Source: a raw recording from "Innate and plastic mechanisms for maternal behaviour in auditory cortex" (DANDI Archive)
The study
Mouse pups away from the nest emit ultrasonic distress calls, and virgin females co-housed with a mother and litter can learn to retrieve them. The authors imaged calcium in excitatory or inhibitory neurons of the auditory cortex of female mice during pure tones, recorded pup calls and tempo-morphed calls, to ask how much call sensitivity is innate and how experience and oxytocin shape it.

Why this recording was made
It is one of many, not chosen for what it shows, and may be uneventful. Mouse EV122 (C57BL/6) is a pup-experienced, co-housed virgin; right auditory cortex, in vivo two-photon imaging of excitatory neurons. Calls with altered inter-syllable intervals were played; the session name suggests versions of call j6a, listed as a prototype. Sound times are not stored. One grey panel: a cell brightens as calcium rises with firing; the indicator is not named. Raw rate 3.9 frames per second; raw frames 1295-1528 of 2020, shown as 230 frames over 58.62 s. A 5-frame (1.3 s) running mean blurs fast changes; fine flicker is photon noise. Contrast is fixed; motion and bleaching are uncorrected. Scale unknown; orientation may be rotated or mirrored.

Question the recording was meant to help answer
Do excitatory neurons in an experienced female change their activity while tempo-morphed calls are played, and if so, which cells and when?

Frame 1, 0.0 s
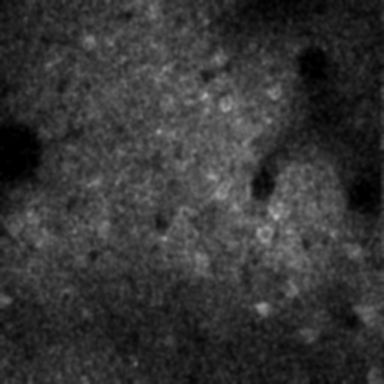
Excitatory neurons of the right auditory cortex are being watched in a living, pup-experienced virgin female. When such a cell fires, calcium enters through voltage-gated channels and binds the indicator, so it brightens within a fraction of a second; extrusion and indicator unbinding usually dim it over about a second or more, making this a slow proxy for spikes. In other studies auditory cortex responds sparsely to sound (PMC5830453), and co-housing and oxytocin strengthen responses to pup calls, work done mainly in the left auditory cortex (PMC8387235), so this right-side field need not behave the same way. Changing the gaps between syllables asks how tightly these neurons are tuned to call rhythm.

At this moment the network looks mostly quiet, though one frame cannot separate resting calcium and expression level from activity. A few somata form rings around a dim centre, including one just below the small central vessel, as expected for an indicator kept out of the nucleus. A compact, more evenly filled cell farther below may be cut off-centre, or carry more indicator or calcium. Most other somata barely exceed the surrounding neuropil, the mesh of dendrites and axons whose combined signal makes the haze. The black gaps are probably blood vessels, which lack indicator and shadow tissue beneath them.

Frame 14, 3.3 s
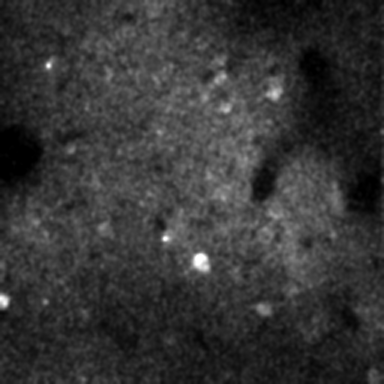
A few excitatory neurons become active, one after another, while most of the population stays quiet. The strongest is a soma below the central vessels that barely stood out from the neuropil at the start. It brightens sharply between 0.5 and 1.0 s and is still bright at 3.3 s. Because calcium should decay over a second or so, it probably kept firing, and a slight dip near 2.6–2.8 s followed by recovery hints at a second burst. A soma at the left edge rises modestly by 1.0 s, sags, and rises further by 3.1 s, also in two steps; a soma in the upper right brightens only once, after about 2.5 s.

Two small spots lead, rising by 0.5 s: one fades within about 2 s, while the one beside a small vessel peaks near 1–1.5 s and decays slowly. They are probably dendrites or other processes crossing the plane. The differing time courses fit sparse, cell-specific firing, but without sound times, call-driven and spontaneous activity cannot be separated. Several ring-shaped somata fade or lose their outline together, so a slight focal shift is likelier than silencing.

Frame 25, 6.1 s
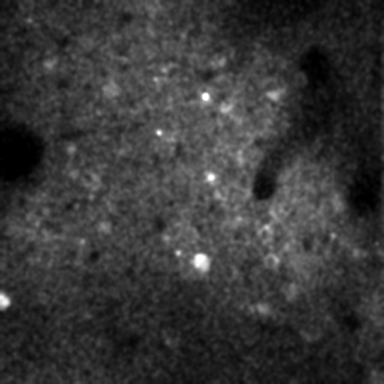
The strongest soma fires a second burst, and then several cells and processes brighten together. That soma climbs past its first peak to the top of the display range at about 4.1 s and declines only slowly by 6.1 s, so the recovery seen earlier was the start of renewed firing. A ring-shaped soma in the upper left brightens from about 3.8 s, peaks near 4.4–4.9 s and has lost most of its gain by 6.1 s, as expected for a brief burst followed by clearance. A compact spot left of the central vessel, probably a dendrite in cross-section, builds from 4.1 to 5.6 s on its own.

From 5.1 to 5.6 s the timing becomes shared: two spots above it, one beside the strongest soma, the left-edge soma, the upper-right soma and faint rings near the central vessel all start to rise, and the neuropil haze across the field gains nearly 10% by 6.1 s. The fine texture of the tissue hardly changes over this step, so a common input or arousal change is as plausible as refocusing. In visual cortex, neuropil signals are coherent over at least 200 µm (PMC5519560). Without sound times, call drive remains untested.

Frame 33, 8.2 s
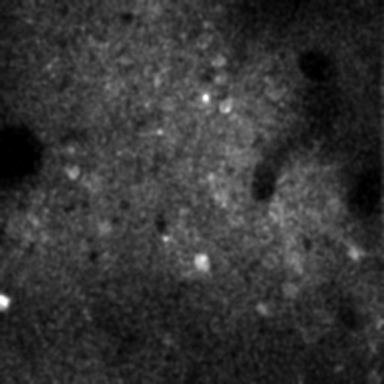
The shared rise peaks at about 6.4 s and subsides, with the neuropil haze, the faint rings, the upper-right soma and most small spots dimming together by 8.2 s. A common calcium event ending would do this. A small depth shift may add to it, because a little vessel above the strongest soma sharpens, but the texture of the field stays much the same, so a large move is unlikely.

The spot left of the central vessel follows its own course: it peaked near 5.6 s, before the rings, and decays smoothly over about two seconds, which supports a separate calcium event in a dendrite. A soma near the large left vessel and an elongated one at the right do the opposite of the rest, brightening from about 6.9 s to a peak near 7.8 s; either could be firing or entering focus. The left-edge soma stays bright, while the strongest soma dims gradually, suggesting slowing firing. One fading upper spot now shows a thin extension, supporting its identity as a neurite. Most somata show no burst of their own.

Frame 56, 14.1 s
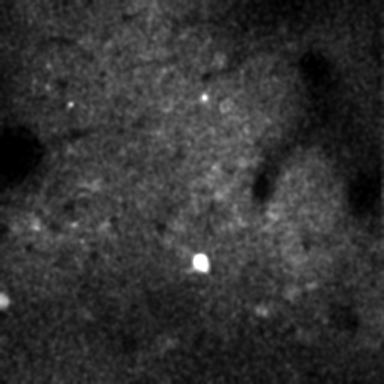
The strongest soma fires its largest burst so far. It dims from 8.2 s to a minimum near 11.0 s, as calcium clears faster than firing replaces it, then rises and jumps to the top of the display range by 12.8–13.1 s, where it remains at 14.1 s. Its position and outline barely change, so renewed spiking explains this far better than a focal shift. Faint extensions beside it at 14.1 s may be its proximal dendrites. The spot beside the upper vessel brightens over the same 11.3–12.8 s, and the haze recovers slightly, so the burst may share its timing with other processes.

The left-edge soma peaks near 9.7 s, dips at 11.3 s, recovers by 12.8 s, then dims, so its course only partly follows that of the strongest cell. A soma in the lower left brightens modestly around 10.2 s and fades, perhaps a brief burst. The soma near the large left vessel is gone by about 9.2 s and the elongated right one by about 11 s. Thin dark vessel profiles appear in the upper left after 13 s as the texture of the field starts to change, so a depth shift is beginning and late spots remain ambiguous. Without sound times, the burst cannot be tied to a call.

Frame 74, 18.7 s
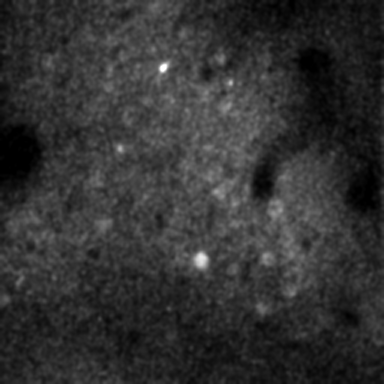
The imaging plane moves to a different depth between about 13 and 15.5 s, and through it the strongest soma winds down smoothly. The vessels and neuropil texture change more here than at any earlier time. The left-edge soma loses most of its signal by about 15 s, during the move, so slower firing cannot be told from leaving the plane, especially at the border.

The strongest soma is less doubtful. It dims gradually before, during and after the move, keeping a shrinking saturated core until about 17.7 s. Saturation hides the true peak and the start of the decline, but several seconds is long for clearance after a single brief burst, so firing probably tapered off rather than stopping at once; strong indicator buffering could also prolong it.

The spot beside the upper vessel fades between 14.8 and 16.4 s, through clearance or the move. An elongated spot farther left, hardly visible at 17.9 s, becomes saturated by 18.7 s, with a faint tail suggesting a dendrite. So steep a rise fits a calcium event, though the small vessel nearby reshapes too. Ring-shaped somata below the central vessel emerge from 17.2 s, probably refocused rather than recruited.

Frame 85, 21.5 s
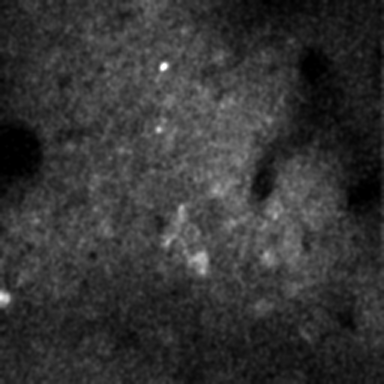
The left-edge soma fires again as the strongest soma keeps winding down, so these two cells again follow separate courses. The left-edge cell stays near background until about 20.5 s, appears by 21.0 s and is bright at 21.5 s. Such a steep rise fits a new burst, although its position at the border means a small tissue movement could add to it.

Around the strongest soma, thin branches emerge above and to its left from 21.0 s, flanking a faint ring-shaped soma, while the bright cell body dims and becomes irregular. If spikes were invading its own dendrites, soma and branches should brighten together, so a slight depth shift exposing its dendrites, or activity in another cell's branches, is likelier. The small upper vessel's disappearance supports a shift.

The elongated upper-left spot peaks near 19.5 s and then declines, its saturated core shrinking steadily by 21.5 s. A rise within a second followed by a slow fall fits a calcium transient in a dendrite or other process better than a constant concentration of indicator. Few somata are visibly active.

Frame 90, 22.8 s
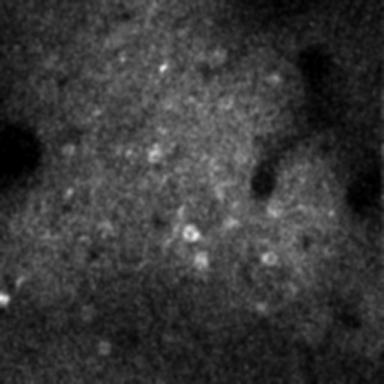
Ring-shaped somata brighten together with the neuropil between them, and one neuron may be firing a burst of its own. The haze gains nearly 10% from about 21 s to a peak near 22.6 s in every part of the field, while a cell at the right, a cluster in the upper centre and faint cells in the lower left become visible. The branches near the strongest soma fade and the central vessel becomes rounder, so the plane has probably shifted; a shared calcium rise could still contribute to the field-wide change.

The ring-shaped soma just above the strongest one stands out: barely visible at 21.5 s, it brightens steadily to become the brightest complete ring by 22.8 s, gaining several times more than the other rings. That excess fits a burst, but refocusing alone might produce it, so persistence or decay with a stable outline is needed to tell.

The strongest soma stays far below its earlier peak, so its firing probably has slowed. The left-edge soma peaks near 22.0 s and starts to dim. The elongated upper spot goes on fading, as expected for clearing calcium.

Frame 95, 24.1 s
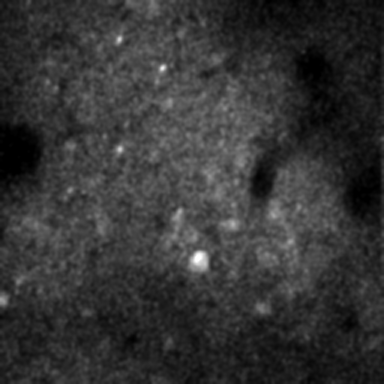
The strongest soma probably fires again while the cells around it fade. After falling for about ten seconds it turns at about 23.0–23.3 s, brightens by some 40% on the display within about a second, and reaches the top of the range at its centre by 24.1 s, rounder but in the same place. The nearby compact soma and the ring below the central vessel hardly change and the haze is falling, so this fast, cell-specific gain is better explained by calcium entry than by refocusing alone. A depth shift probably contributes, because the central vessel narrows and elongates.

The ring-shaped soma just above it dims from about 23.0 s and is faint and poorly outlined by 24.1 s, as the ring-shaped soma at the right and the upper-central cluster also fade. Losing half its signal in little over a second fits clearance after a brief burst, but its loss of outline alongside other rings also fits leaving the plane, so that case stays open. Two compact spots, probably neurites, sharpen by 23.6 s and are equally ambiguous. The left-edge soma dims, through calcium clearance, movement or both.

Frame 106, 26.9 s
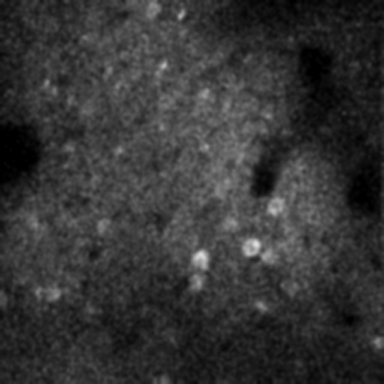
A different layer of cell bodies drifts into the imaging plane, and one neuron within it may also be firing. The thin branches beside the strongest soma fade by about 25.1 s and the small neurite spots weaken. Several somata then emerge together at 25.9–26.9 s: one directly below the strongest cell, a pair in the lower left, and one beneath the central vessel that resolves from a blur into a ring. Sharpening in separate places, as that vessel broadens slightly, fits refocusing better than shared recruitment.

The ring-shaped soma to the right of the strongest cell is the best candidate for firing. It is barely visible at 25.6 s and outshines the other rings by 26.9 s, whereas its immediate neighbour changes much less. Its absence beforehand means refocusing could still explain it.

The strongest soma peaks near 24.6 s and then dims steadily, as expected when a burst ends and calcium is cleared. Its centre becomes darker than its rim, so a cut nearer the nucleus probably adds to the fall. The left-edge soma nearly disappears.

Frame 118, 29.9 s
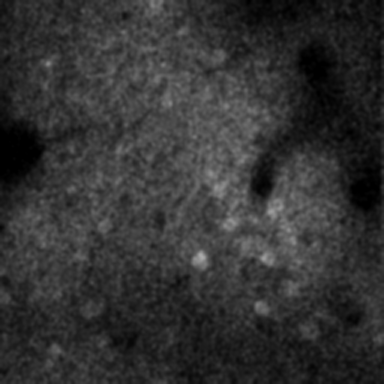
The candidate firing cell to the right of the strongest soma quickly loses its signal, as expected if a brief burst ended and calcium was cleared. Its ring dims by 27.4 s and is only a faint disc by about 28 s, while the soma beneath the central vessel still holds its brightness and ring. That modestly strengthens the case for firing, but its outline blurs as it fades and the plane is still moving until about 28 s, so leaving focus could contribute.

The tissue probably keeps drifting in depth afterward. The central vessel narrows and its curved upper part darkens, and a thin vessel appears beside the large left one. Meanwhile the lower-left pair and the cell below the strongest soma fade, and the fading ring's right-hand neighbour changes from a faint ring to a compact, brighter body by 28.9 s, more likely a cut away from its nucleus than a new burst.

The strongest soma fills in, holds until about 28.9 s, then dims, through slower firing, movement or both. The haze swells by several percent around 28.8 s and falls again, but few somata brighten with it.

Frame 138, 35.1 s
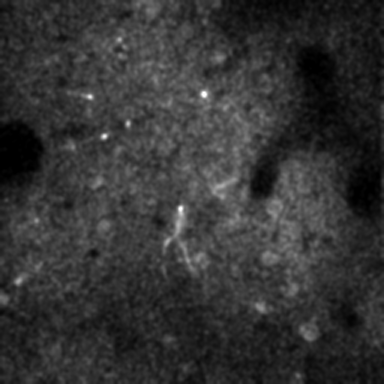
Several dendrites light up across the upper and central field within about two seconds, while no soma joins them strongly. A forked process beside the strongest cell is faint at 34.3 s and bright along its trunk and both branches by 35.1 s. That fits calcium spreading through one dendrite during a spike or dendritic event, and the central vessel changes little over that last step. However, branches appeared near here at 21 s during a depth shift, and rings soften as these brighten, so refocusing could contribute. One upper spot leads at 33.3 s and sharpens; three more to its left appear by 35.1 s, two with thin tails that mark them as neurites. Their clustered onset could reflect shared input or one common movement.

Earlier, a lower-right soma probably fires: it roughly doubles in brightness from about 30.0 to 31.2 s while the compact soma beside it does not change, partly fades by 32.3 s, and gains a little again near 34 s as a clear ring. A change of plane could add to this. A lower-left soma brightens at 31.7 s and fades by 34.3 s, perhaps a brief burst. The strongest soma dims by 32.5 s to a weak ring, through slower firing, refocusing or both.

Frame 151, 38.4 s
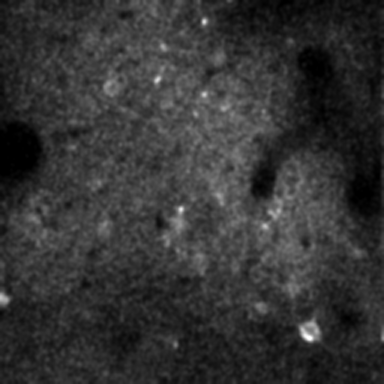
The ring-shaped soma at the lower right fires a burst at the end of this interval, much larger than its rise near 31 s. It weakens until about 37.1 s, recovers by 37.9 s, then brightens steeply by 38.4 s around a still-dark nucleus. Its outline and short process stay in place and the compact soma beside it barely changes, so calcium entry explains the last step better than refocusing. The left-edge soma also brightens, from about 37.4 s, so the two onsets are staggered. A ring-shaped soma in the upper left, which fired near 4–5 s, brightens modestly from about 37.6 s, and the neuropil haze swells by nearly 10% between 36.6 and 38.2 s; these may share an input, or a slight refocusing.

Elsewhere, the forked dendrite loses its branches while its upper tip persists, the upper-left neurites vanish, and rings below the central vessel give way to beaded spots, as a small dark vessel profile appears beside the fork. Clearing calcium could explain the fading, but the vessel change suggests some movement, so shared dendritic input at 35 s remains unproven. Two upper spots rise together from about 35.6 s, peak near 36.6–36.9 s and fade, and remain ambiguous.

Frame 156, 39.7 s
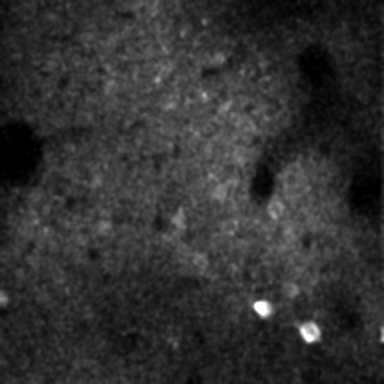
The compact soma beside the lower-right ring-shaped cell now fires strongly, making two neighbours active in close succession. It is dim and steady at 38.4 s, climbs quickly and reaches the top of the display range by about 39.2–39.4 s without moving. The frame averaging could stretch an abrupt onset into this ramp, so spiking may have begun within a frame or two. Shared input or a direct connection could explain the pairing, as could chance; without sound times, a call response cannot be distinguished from spontaneous firing.

The ring-shaped cell goes on brightening to its own peak near 39.3 s, only about half a second before its neighbour's, while its dim centre partly fills and a thin neurite appears briefly on its near side. Its firing probably continued into this interval, though a slightly different cut could add to the filling. The haze falls throughout, so these two cells are not riding on a field-wide rise. A small depth shift is possible: beaded spots below the central vessel give way to a ring, and the forked dendrite's tip fades. That shift alone poorly explains the compact cell's large rise. The left-edge soma dims.

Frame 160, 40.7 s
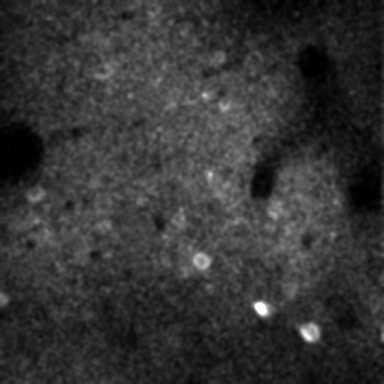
The strongest soma, which had declined to little more than neuropil level since its burst near 24 s, begins to fire again at the very end of this interval. It lies to the upper left of the two lower-right neurons and is now cut through its nucleus. It is a faint disc until 40.2 s, rises slightly by 40.4 s, then becomes a clear ring around a dark centre by 40.7 s. Because each frame averages 1.3 s, such a late step suggests a very recent calcium rise, still only partly counted. Refocusing may contribute: from 40.4 s, fainter rings emerge beside the large left vessel and in the upper field, while the ring below the central vessel breaks up, a triangular soma loses its filled look and small dark vessel profiles sharpen. The ring's gain exceeds theirs, so whether it persists or decays will help decide.

The compact neighbour stays saturated, although its bright area shrinks, and the adjacent ring-shaped cell dims as its thin process fades. Calcium clearance as firing slows fits both. The neuropil haze swells by nearly 10% between about 39.4 and 40.8 s, so the new rise may be part of a shared change, though most somata show no burst.

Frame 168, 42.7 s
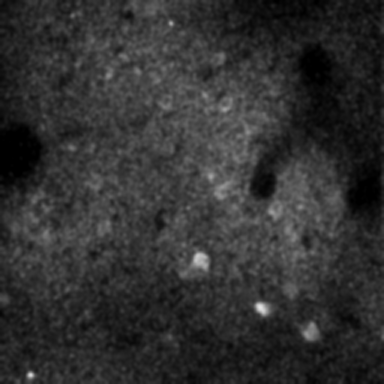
The strongest soma did fire again, which settles the doubt left at 40.7 s. Its ring keeps its place and dark nucleus while brightening through 41.0 s to a peak near 41.5 s, as the faint rings elsewhere stay faint, so calcium entry explains the rise better than refocusing. It then dims by 42.7 s, as expected for a brief burst followed by clearance.

The two lower-right cells dim throughout, the compact one leaving saturation only late, so three nearby neurons have peaked in turn over about two seconds: the ring-shaped cell, the compact one, then the strongest soma. Sequential or shared input could do this, but so could chance.

The decay is not purely calcium. From 41.7 s the strongest soma's centre fills and its outline becomes angular, and the lower-right ring loses its dark centre, so the plane probably shifts away from their nuclei. A dim patch beside the firing soma, perhaps its dendrite or a neighbour, strengthens by 42.0 s. Isolated bright spots near the upper edge and later in the lower-left corner are ambiguous.

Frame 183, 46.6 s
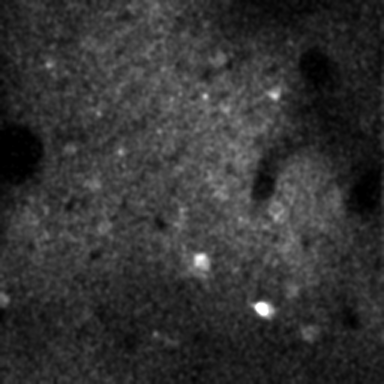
The strongest soma and the compact soma fire again in turn, while the lower-right ring-shaped cell drops out. The strongest soma brightens from about 43.0 s, only two seconds after its last peak, saturates around 44.0 s and then dims, so it fired at least two bursts in quick succession. The compact soma keeps losing calcium until about 44.5 s, rises steeply to saturation by 45.3 s and peaks near 45.8 s, some six seconds after its first peak. Both stay in place, and the ring below the central vessel barely changes, so renewed spiking explains these rises better than refocusing.

The lower-right ring-shaped cell only fades. Its absence from this second round weakens the idea of a fixed three-cell sequence and favours separately timed bursts, though call drive remains untested.

The patch beside the strongest soma weakens as that soma brightens, making it less likely to be its dendrite. The upper-right soma, near its vessel, reappears from 45.3 s where it brightened near 3 s, now with a short tail that may be a process of its own. Other upper spots turn over as faint rings blur, so a small depth shift could contribute there.

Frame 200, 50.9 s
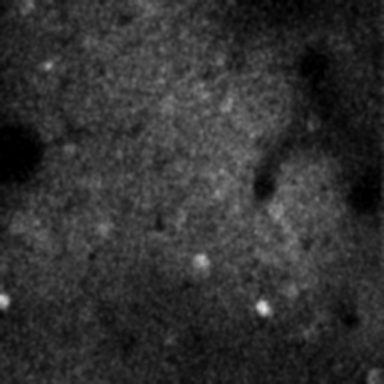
The two neurons that had just burst again wind down without firing further, while the left-edge soma takes its turn. The compact soma falls steadily, keeping a shrinking saturated core until about 49.4 s, and the strongest soma above it fades into a smoother, filled disc. Their slow decline fits calcium clearance with tapering spikes. Depth shifts may contribute, because the compact cell's thin side process disappears after 47.4 s and the lower-right ring-shaped cell is almost gone by 50.9 s.

The left-edge soma comes on as these two fade, rising from faint at 48.1 s to a peak near 50 s and already dimming by 50.9 s. It probably fires another burst, although its border position leaves movement possible.

A ring near the one below the central vessel emerges from 48.6 s, is clear at 49.4 s, and vanishes by 50.9 s; an upper-left spot and the upper-right soma brighten briefly with it, as the haze swells by about 5%. The tissue texture is steady during that rise and changes sharply only after 50 s, so shared activity is possible for the onset, whereas the disappearance is probably a move to another depth. Most somata show no burst.

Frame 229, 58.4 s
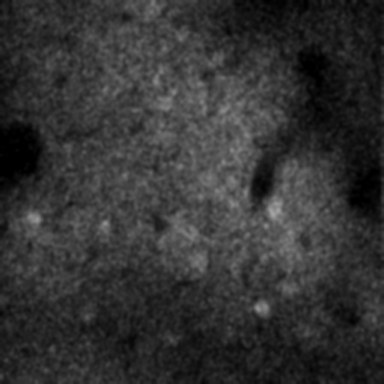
A soma below the large left vessel fires what is probably one brief burst, while the earlier active cells fall toward rest. It is a faint patch until 55.8 s, rises from 56.1 s to a peak near 57.0 s, and has lost about half of that gain by 58.4 s, whereas its nearest neighbouring soma barely changes, so fast calcium entry and clearance fit better than refocusing. Small spots, probably neurites, appear elsewhere around 56–57 s and are gone by 58.4 s; shared input or a small movement could explain their coincidence.

The left-edge soma fades by 54.8 s and the compact soma dims steadily to its starting level without a third burst, as calcium clears and firing slows. The strongest soma is back near its starting level by about 53.5 s. The tissue moved to another depth at about 50–52 s, so part of these losses may be optical. A ring-shaped soma just above the strongest one, the cell that flared near 22.8 s, starts to reappear after 57.9 s as the haze rises across the field and a nearby small vessel changes shape, so refocusing or a shared calcium rise could explain it.

Across this recording, a few excitatory neurons burst at different times, with no burst shared by most somata. Without sound times, none of this activity can be assigned to call tempo.

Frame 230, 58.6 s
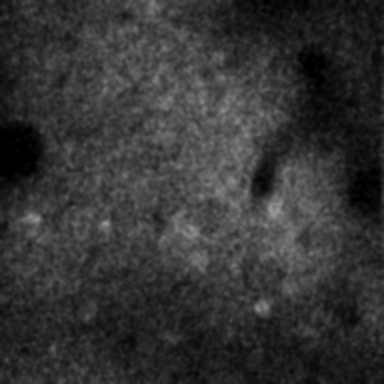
No neuron fires a clear new burst in this last step, but the field is not quite still. The neuropil haze is in the middle of a rise, having gained several percent over the last three-quarters of a second, and the ring-shaped soma just above the strongest cell gains contrast with it. The compact soma at the lower right and the small bright cell below the large left vessel change little, so each probably holds some leftover calcium or simply more indicator. Consecutive frames share most of their averaged data and lie only about a quarter of a second apart, so a real calcium rise would be only partly counted.

A faint ring also appears beside the left neurite spot, while the lower end of the central vessel shortens and the small dark profile beside the brightening soma softens. These vessel changes favour a slight change of focal plane, though a shared rise in neuropil calcium just starting when the recording stops cannot be excluded. The recording therefore ends with sparse somatic activity, and its link to call tempo remains untested.

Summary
In excitatory neurons of the auditory cortex, spikes admit calcium faster than it is cleared, so bursts appear as quick brightening followed by slow dimming. Here, a few neurons burst repeatedly while most stayed near the neuropil level. The soma below the central vessels fired most often: at 0.5–1.0 s, 3.3–4.1 s, 11–13 s, probably 23–24.6 s, then 40.4–41.5 s and 43–44 s, when its nucleus was partly in view. A lower-right ring-shaped cell probably fired at 30–31 s and clearly at 38–39 s, and its compact neighbour at about 39 and 45 s. The left-edge soma rose by about 1, 3, 6, 21, 37.4 and 49 s, less certainly because it lies at the border. A soma near the large left vessel probably fired at 56–57 s. By 58.6 s these cells were dim or fading. The plane changed depth at about 13–15.5, 26–28, 31–35 and 50–52 s, which explains much of the other turnover. No burst was shared by most somata, but the neuropil haze swelled by about 5–10% across the field several times, for example near 6.4, 22.6, 38 and 40.8 s.

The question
The movie answers this only partly. Some excitatory neurons clearly change their activity during the session: the soma below the central vessels (from 0.5, 11 and 40.4 s), the lower-right ring-shaped cell (38–39 s) and its compact neighbour (39–41 and 45–48 s). The frame at 40.7 s shows all three above their brightness at 0.0 and 58.6 s, with stable positions. Whether calls drive the bursts, or tempo matters, is not answered at all, because sound times are missing and spontaneous firing looks the same. One experienced animal without a comparison also cannot reveal an effect of experience. Uncorrected movement and averaging mean weak responses could be missed; in other work, one- and two-spike events often escape detection in population imaging (PMC8060029).

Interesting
1. The same few neurons burst repeatedly at irregular intervals while neighbours stay quiet. In another recording of the same field in this mouse, with prototypical calls, the soma below the central vessels and the compact cell again burst repeatedly, while the lower-right ring-shaped cell had no large burst. So these two cells are active across stimulus sets, and could be broadly call-responsive, intrinsically excitable, or simply better labelled. I am fairly sure of the recurrence, unsure of the cause. Repeating the sounds with recorded times, plus silent periods and cell-attached recording, would separate these.

2. The neuropil haze rises and falls in all quadrants together, and onsets in small processes and somata tend to fall on its rises, more than shifted timings would give; the same holds in two other recordings from this mouse. The two most reliable burst cells, taken singly, do not follow it. Shared input or arousal could do this, and neuropil in visual cortex is similarly coherent (PMC5519560), but small movements could brighten everything too; the cause is uncertain. Sound times, pupil and movement tracking, and a calcium-insensitive label would test it.

3. Calcium takes several seconds to fall after the largest bursts, with half-decay times of about 2 to 4 s for the most active cells against 1 to 2 s for briefer events. Firing probably outlasts the initial burst, though saturation, strong indicator buffering and depth changes could prolong or distort the signal; confidence is moderate. Simultaneous electrical recording, or faster imaging at several depths, would distinguish sustained spikes from slow clearance and movement.

